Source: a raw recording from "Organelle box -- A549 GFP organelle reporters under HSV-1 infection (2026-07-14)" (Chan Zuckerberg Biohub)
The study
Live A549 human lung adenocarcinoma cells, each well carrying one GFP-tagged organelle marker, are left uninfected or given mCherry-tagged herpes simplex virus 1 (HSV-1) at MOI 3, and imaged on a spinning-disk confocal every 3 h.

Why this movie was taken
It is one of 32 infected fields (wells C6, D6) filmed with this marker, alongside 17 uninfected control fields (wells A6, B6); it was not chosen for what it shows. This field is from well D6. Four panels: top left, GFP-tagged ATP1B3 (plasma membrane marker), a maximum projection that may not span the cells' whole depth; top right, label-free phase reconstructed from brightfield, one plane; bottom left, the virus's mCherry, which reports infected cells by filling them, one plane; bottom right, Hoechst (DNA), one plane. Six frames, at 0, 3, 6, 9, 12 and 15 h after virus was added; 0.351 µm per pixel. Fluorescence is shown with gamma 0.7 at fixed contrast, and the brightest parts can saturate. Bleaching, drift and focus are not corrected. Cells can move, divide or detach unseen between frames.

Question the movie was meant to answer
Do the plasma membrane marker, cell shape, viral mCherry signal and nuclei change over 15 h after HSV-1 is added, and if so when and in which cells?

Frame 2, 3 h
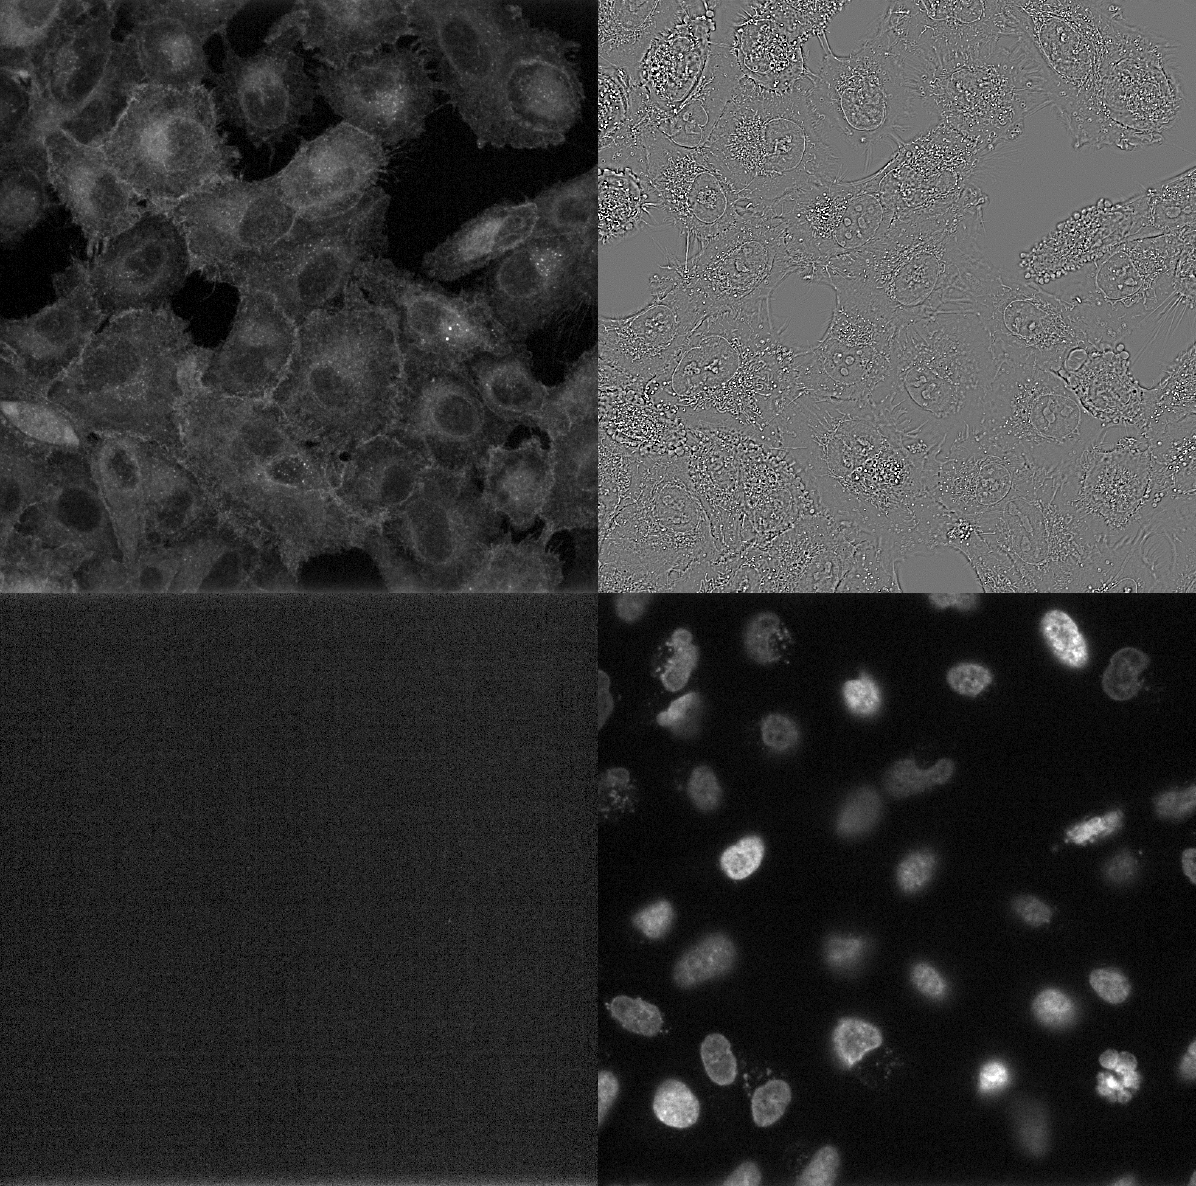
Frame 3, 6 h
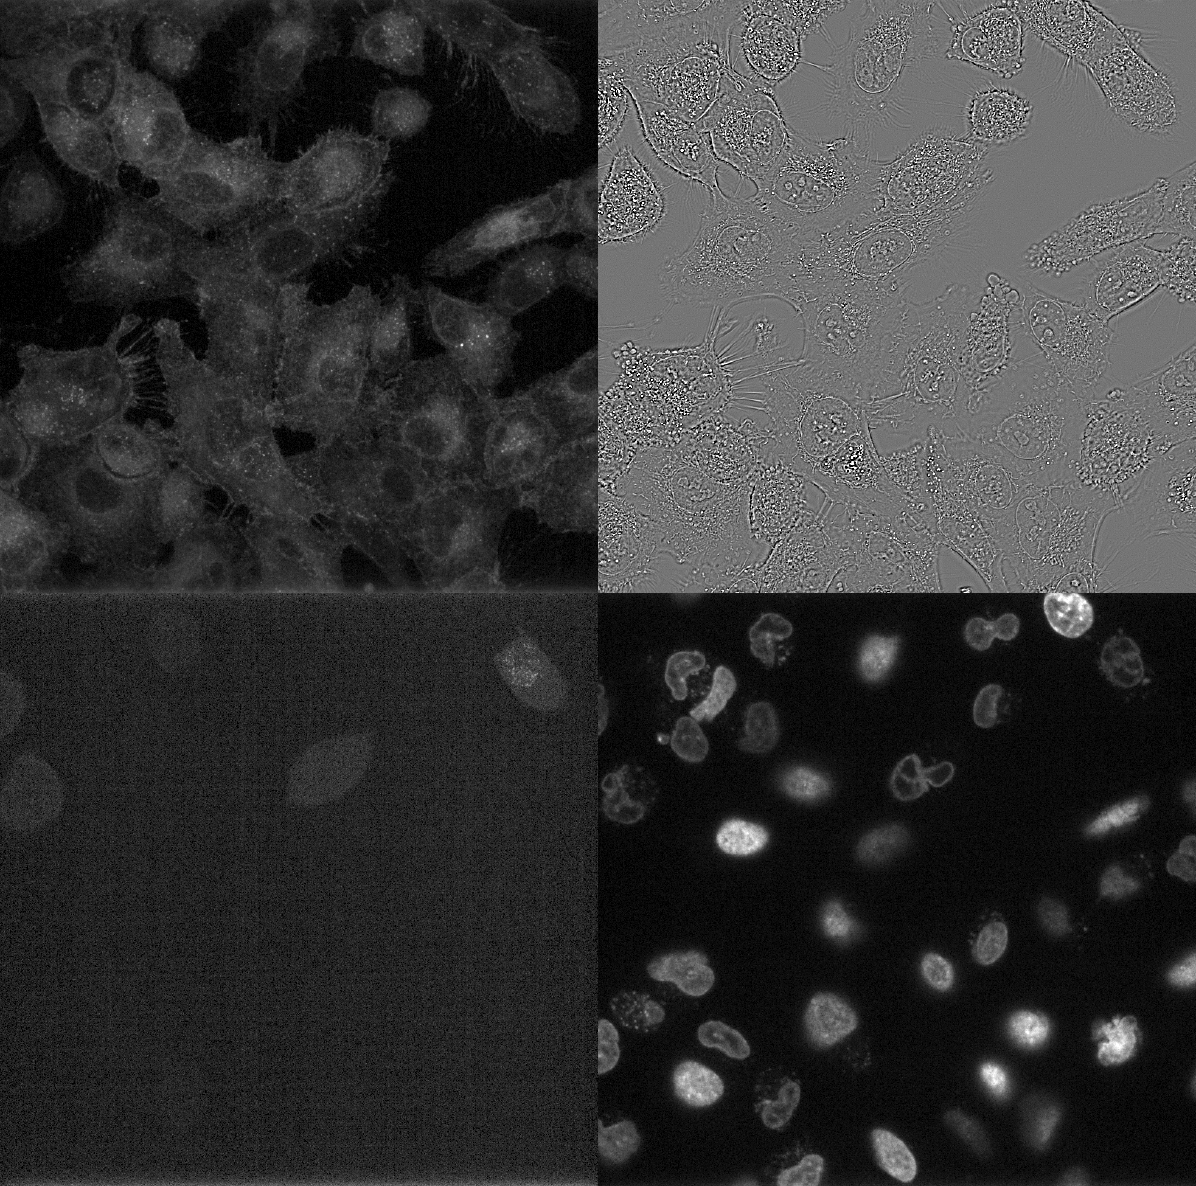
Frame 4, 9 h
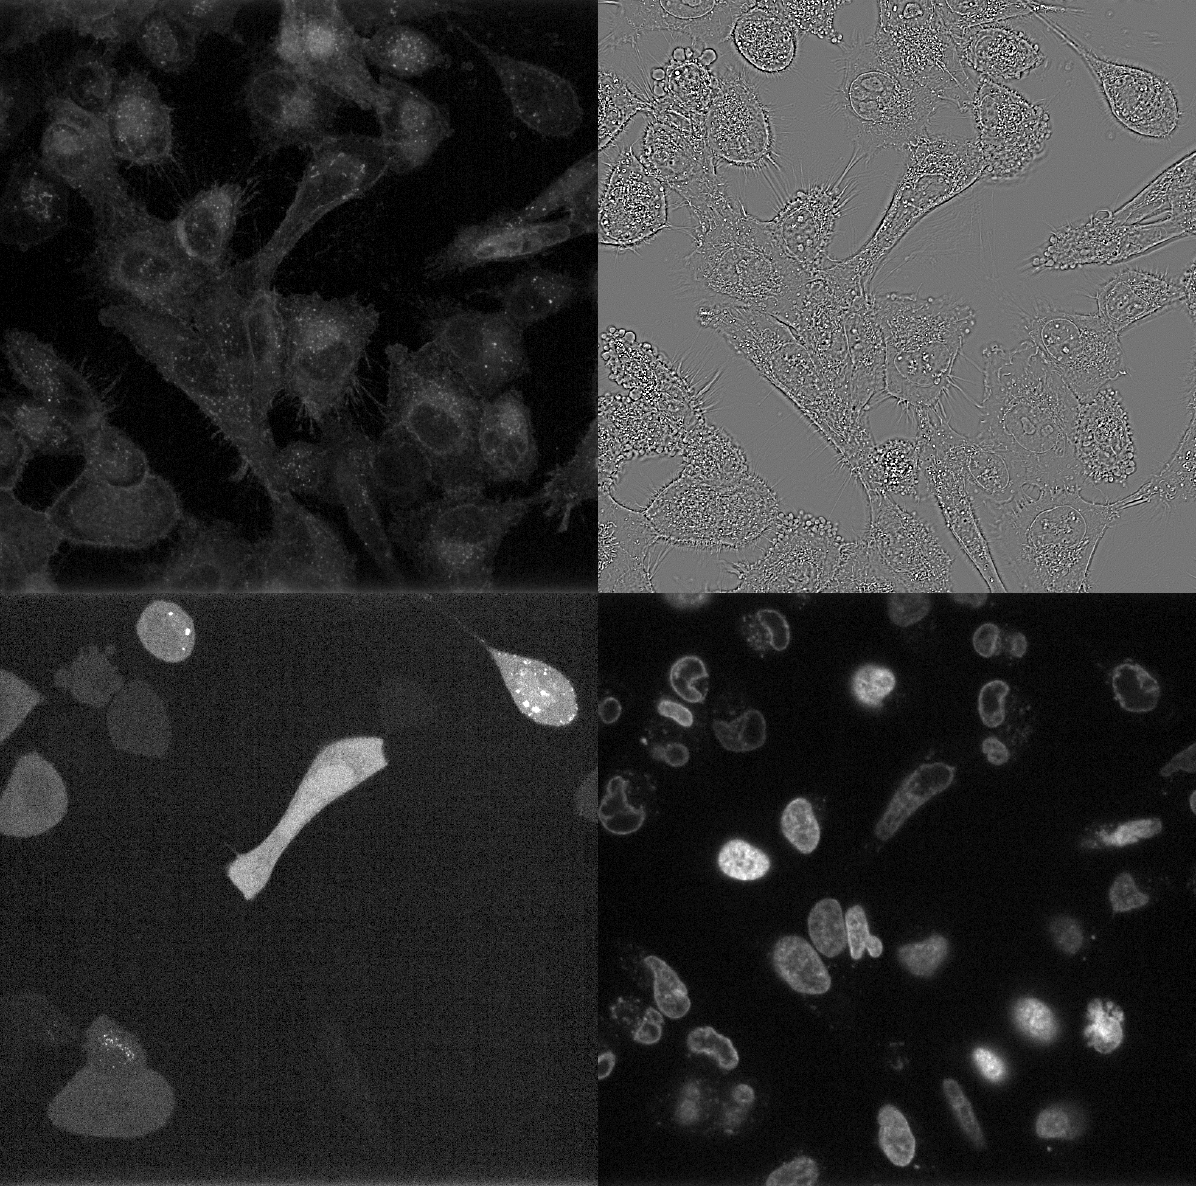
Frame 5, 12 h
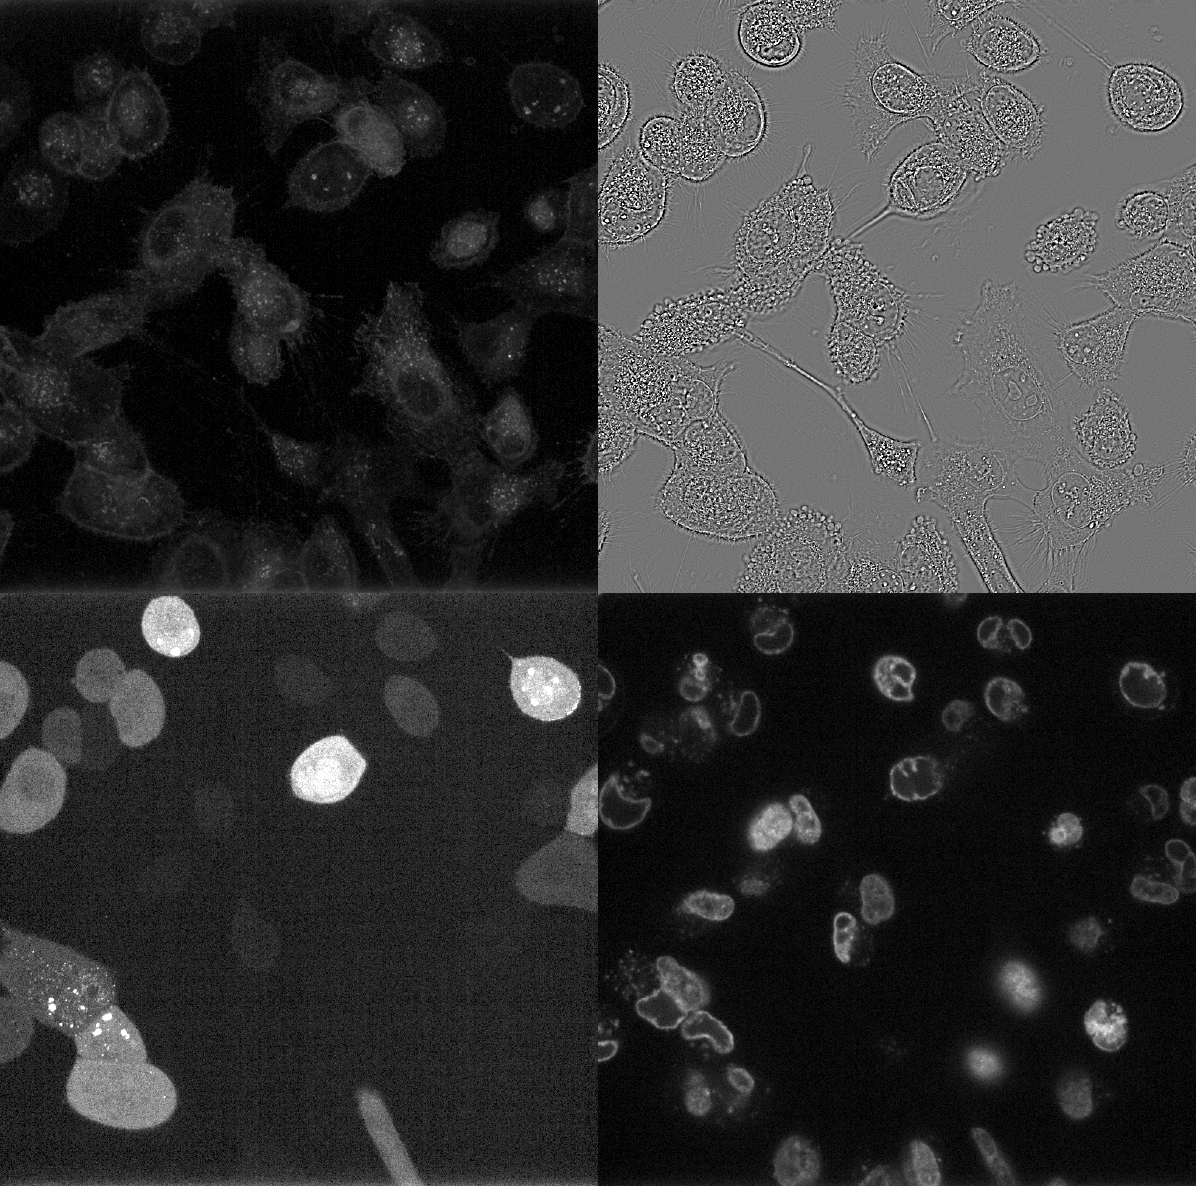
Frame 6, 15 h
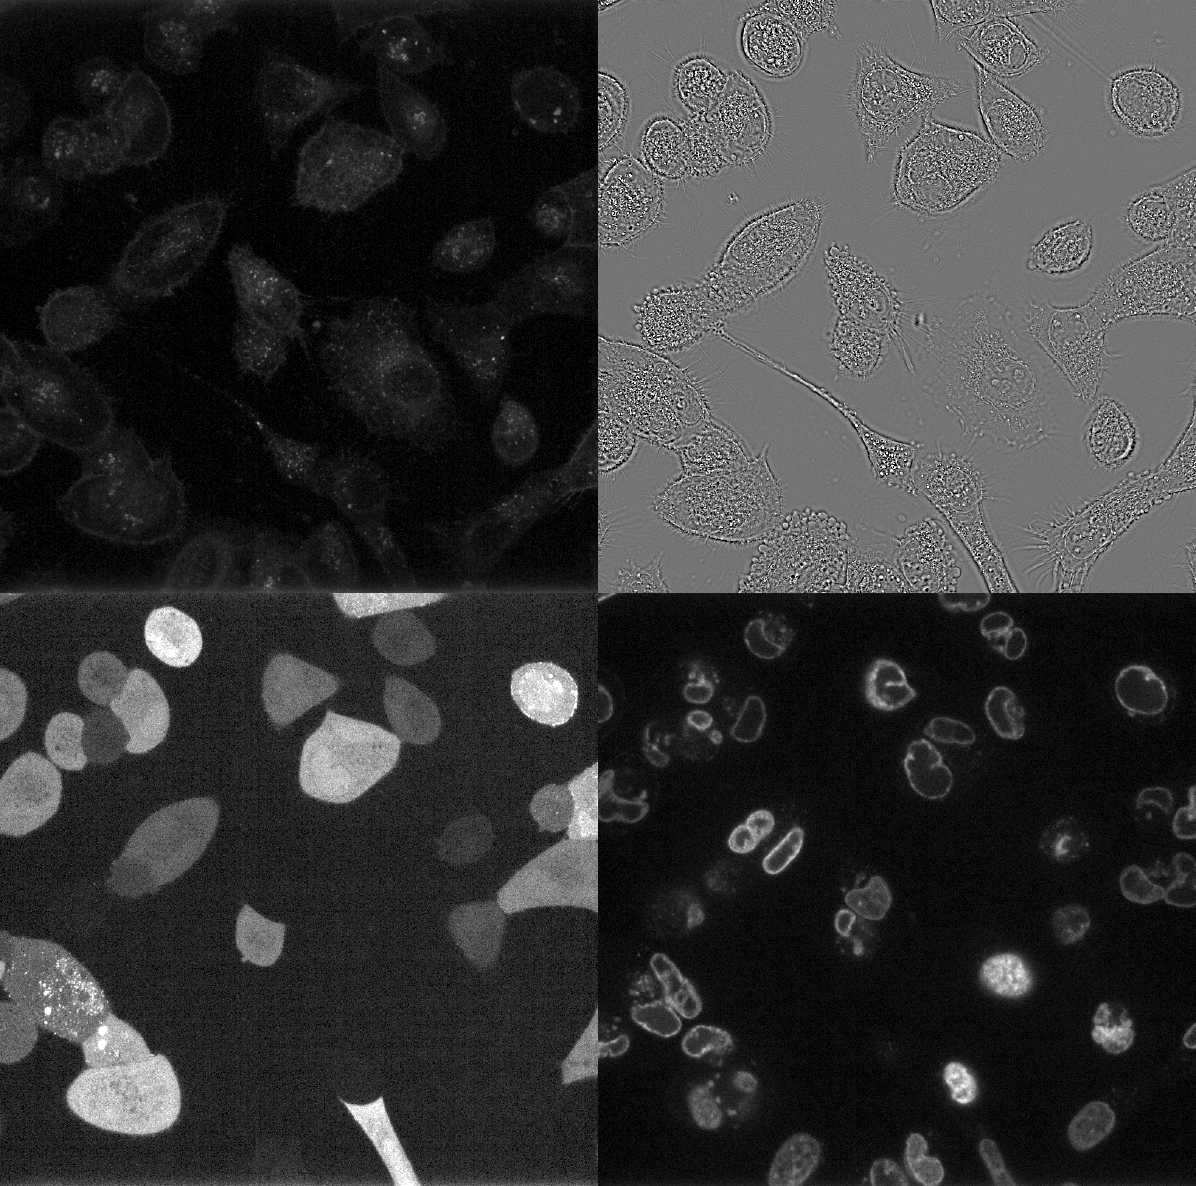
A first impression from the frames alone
Two filled nuclei become matching chromatin rims within 3 h inside one apparently shared cytoplasm. Frames: at 12 h two adjacent nuclei are still well filled and only one lies in a faintly positive cell. At 15 h both are thin, similar rims in one evenly labelled body whose reporter is clearly brighter than before, so this is new expression and not just dilution. Elsewhere neighbouring nuclei remodel out of step. Inference: fusion may synchronise nuclei, with viral regulatory or replication proteins from the advanced partner reaching a nucleus that held lagging or silent viral genomes and triggering it. Coincident infection of two cells, or one binucleate cell from the start, would look similar.

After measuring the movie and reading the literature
Two nuclei remodel as their cells appear to merge
In one pair of herpes-infected lung cancer cells that seem to have merged between 12 and 15 hours, both nuclei pushed their DNA to the edge in the same interval, but one looked ahead throughout and lone infected nuclei can change within 3 hours too, so this one film cannot show that merging caused it.

First, what is missing. The claim that cell fusion makes infected nuclei remodel together needs a membrane marker that works at 15 h, viral proteins or genomes imaged in each nucleus, and many pairs. There is one pair, and the pooled synchrony test across four infected fields was not significant and had little power.

What is seen in that pair is real. At 9 h two cells are separate. At 12 h the right one is faintly mCherry-positive and the left nucleus is at background. At 15 h both nuclei lie in one lens-shaped body at equal reporter level (48.0 and 46.9), with no step between them, whereas a small dim cell on its edge gives a clear one. Summed mCherry rises about 21-fold, so the reader was right about new expression. Fusion is the best reading but is inferred. A GFP streak lies between the nuclei and could be membrane or internal puncta; GFP does not reveal proven boundaries in that frame either.

'Matching' is not supported. A rim-to-core Hoechst index, rising in four of four infected fields and in neither of two controls, puts the right nucleus ahead at each time: 1.20, 1.14, 3.41, against 0.91, 0.82 and then 1.95 and 1.48 for the left nucleus's two lobes. The right was partly cleared at 12 h and the left was soft in focus then. Nuclear identities across the 3 h gap are inferred from position and Hoechst sums.

Does the speed need fusion? Probably not for the left nucleus: 13 of 81 in-focus, filled nucleus-intervals pass 1.48 within 3 h, against 0 of 33 in a control, and at least three are filled nuclei that ring with no second nucleus visible in the same labelled area. Against this, none of the 81 reaches 3, so the right nucleus's step is larger than any comparison; that nucleus, however, is the more advanced one, not the one said to be triggered.

The nearest work opened shows HSV-1 margination with growing replication compartments, onset varying by more than 3 h between cells, HSV-1 syncytia, and protein sharing after VZV fusion. What is left as new is only the idea that fusion advances a lagging HSV-1 nucleus. It is untested here, at about 15%. Single planes and a depth-limited projection could exaggerate the chromatin change and make overlap look like fusion, but not produce the reporter rise.

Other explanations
1. Fusion delivered viral proteins or genomes that triggered the silent left nucleus: about 18%. For: left cell at background at 12 h, shared label and margination at 15 h; the right nucleus's large jump (0 of 81 comparison intervals reach 3) shows an unusually fast step but is in the more advanced partner, not the silent one. Against: the lag between nuclei is not closed, some lone nuclei convert in 3 h, n=1. Equal mCherry follows from diffusion and does not show which nucleus expresses it.
2. No fusion, two closely packed cells with matching reporter: about 12%. For: a GFP streak lies between the nuclei at 15 h, the brightest GFP inside the body, with peaks of about 10-21; it could be a leftover membrane or a cluster of internal puncta. It does not visibly run from edge to edge. At proven boundaries in the same frame GFP is only about 0-8, so GFP can neither prove nor exclude a membrane here. Against: match within about 2%, where 4% of random positive pairs match within 5%, and no mCherry step.
3. One binucleate cell from the start: under 5%. Against: separate cells at 9 h, different mCherry at 12 h.
4. Focus or single-plane sampling: it can exaggerate the left nucleus's change, but not create the rings: the 15 h image is sharp and neither control field develops comparable rings.

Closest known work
Nearest opened: PMC6832731, live Hoechst and EYFP-ICP4 imaging of HSV-1: chromatin moves to the nuclear rim as replication compartments enlarge and coalesce. Same remodelling; no fused pairs in the passages read.
PMC5671993 (opened): mCherry HSV-1 at MOI 5, onset differs by more than 3 h between cells; explains leading and lagging neighbours.
PMC4431828 (opened): VZV syncytia mix cytoplasm and proteins, with nuclei of recruited cells inside; no chromatin timing in the passages read.
PMC5962101 (opened): HSV-1 syncytia scored by nuclei in Vero cells, wild-type strains fusing under salubrinal; no synchrony in the passages read.
PMC6570482 (opened): cell-to-cell variation and abortive HSV-1 infection.
PMC5378911 (abstract opening only): marginalised chromatin.
Left as new: only the untested idea that fusion advances a lagging HSV-1 nucleus. Searches in checks returned no direct test.

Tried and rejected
All measurements that failed, or went against one reading:
- Pooled synchrony at 15 h, four infected fields: mCherry-matched neighbours (within 5%, 32-60 px) median log index difference 0.31 (n=10), unmatched neighbours 0.64 (n=10), distant positive pairs 0.43 (n=1035); P=0.21 and 0.27. The direction favours synchrony but is not significant. Some pairs are lobes of one nucleus, some saturated, and the lens pair is included, so it is not evidence either way.
- Stricter search (12 and 15 h): 3 pairs, two being the right lens nucleus against the two lobes of its partner; more different than unshared pairs (0.83 against 0.28, P=0.003). Rejected as non-independent.
- First conversion rate, 6 of 25 past 1.3, included defocused nuclei. Replaced by the focus-filtered 13 of 81 past 1.48; at a stricter focus cut 6 of 37. Two earlier examples are withdrawn as clean ones: other4 (194,260) was blurred at 12 h, and other3 (258,194) already showed part-rings.
- One control nucleus in B6_2 (1 of 39 at 12-15 h) passed 1.48 without a focus filter, none with it; the filtered controls number only 33.
- GFP as a fusion test: fails at known boundaries.
- Central body: area 7,060, 4,048, 7,397 px and mean 115, 181, 115 at 9, 12, 15 h, with 12% of 12 h pixels saturated. Rounding and spreading give the same numbers, so dilution does not prove fusion there.
- Touching cells at about (245,330) and (275,310), main movie, remain out of step at 12 and 15 h with an mCherry boundary; one example agreeing with the reader.
- Could processing have produced it? Fluorescence is gamma-compressed and was linearised. Hoechst and mCherry are single planes, so a nucleus can look more or less filled as focus shifts; GFP is a projection that may omit depth, so overlap and fusion can look alike. These could affect the degree of change and the fusion call, not the reporter rise.

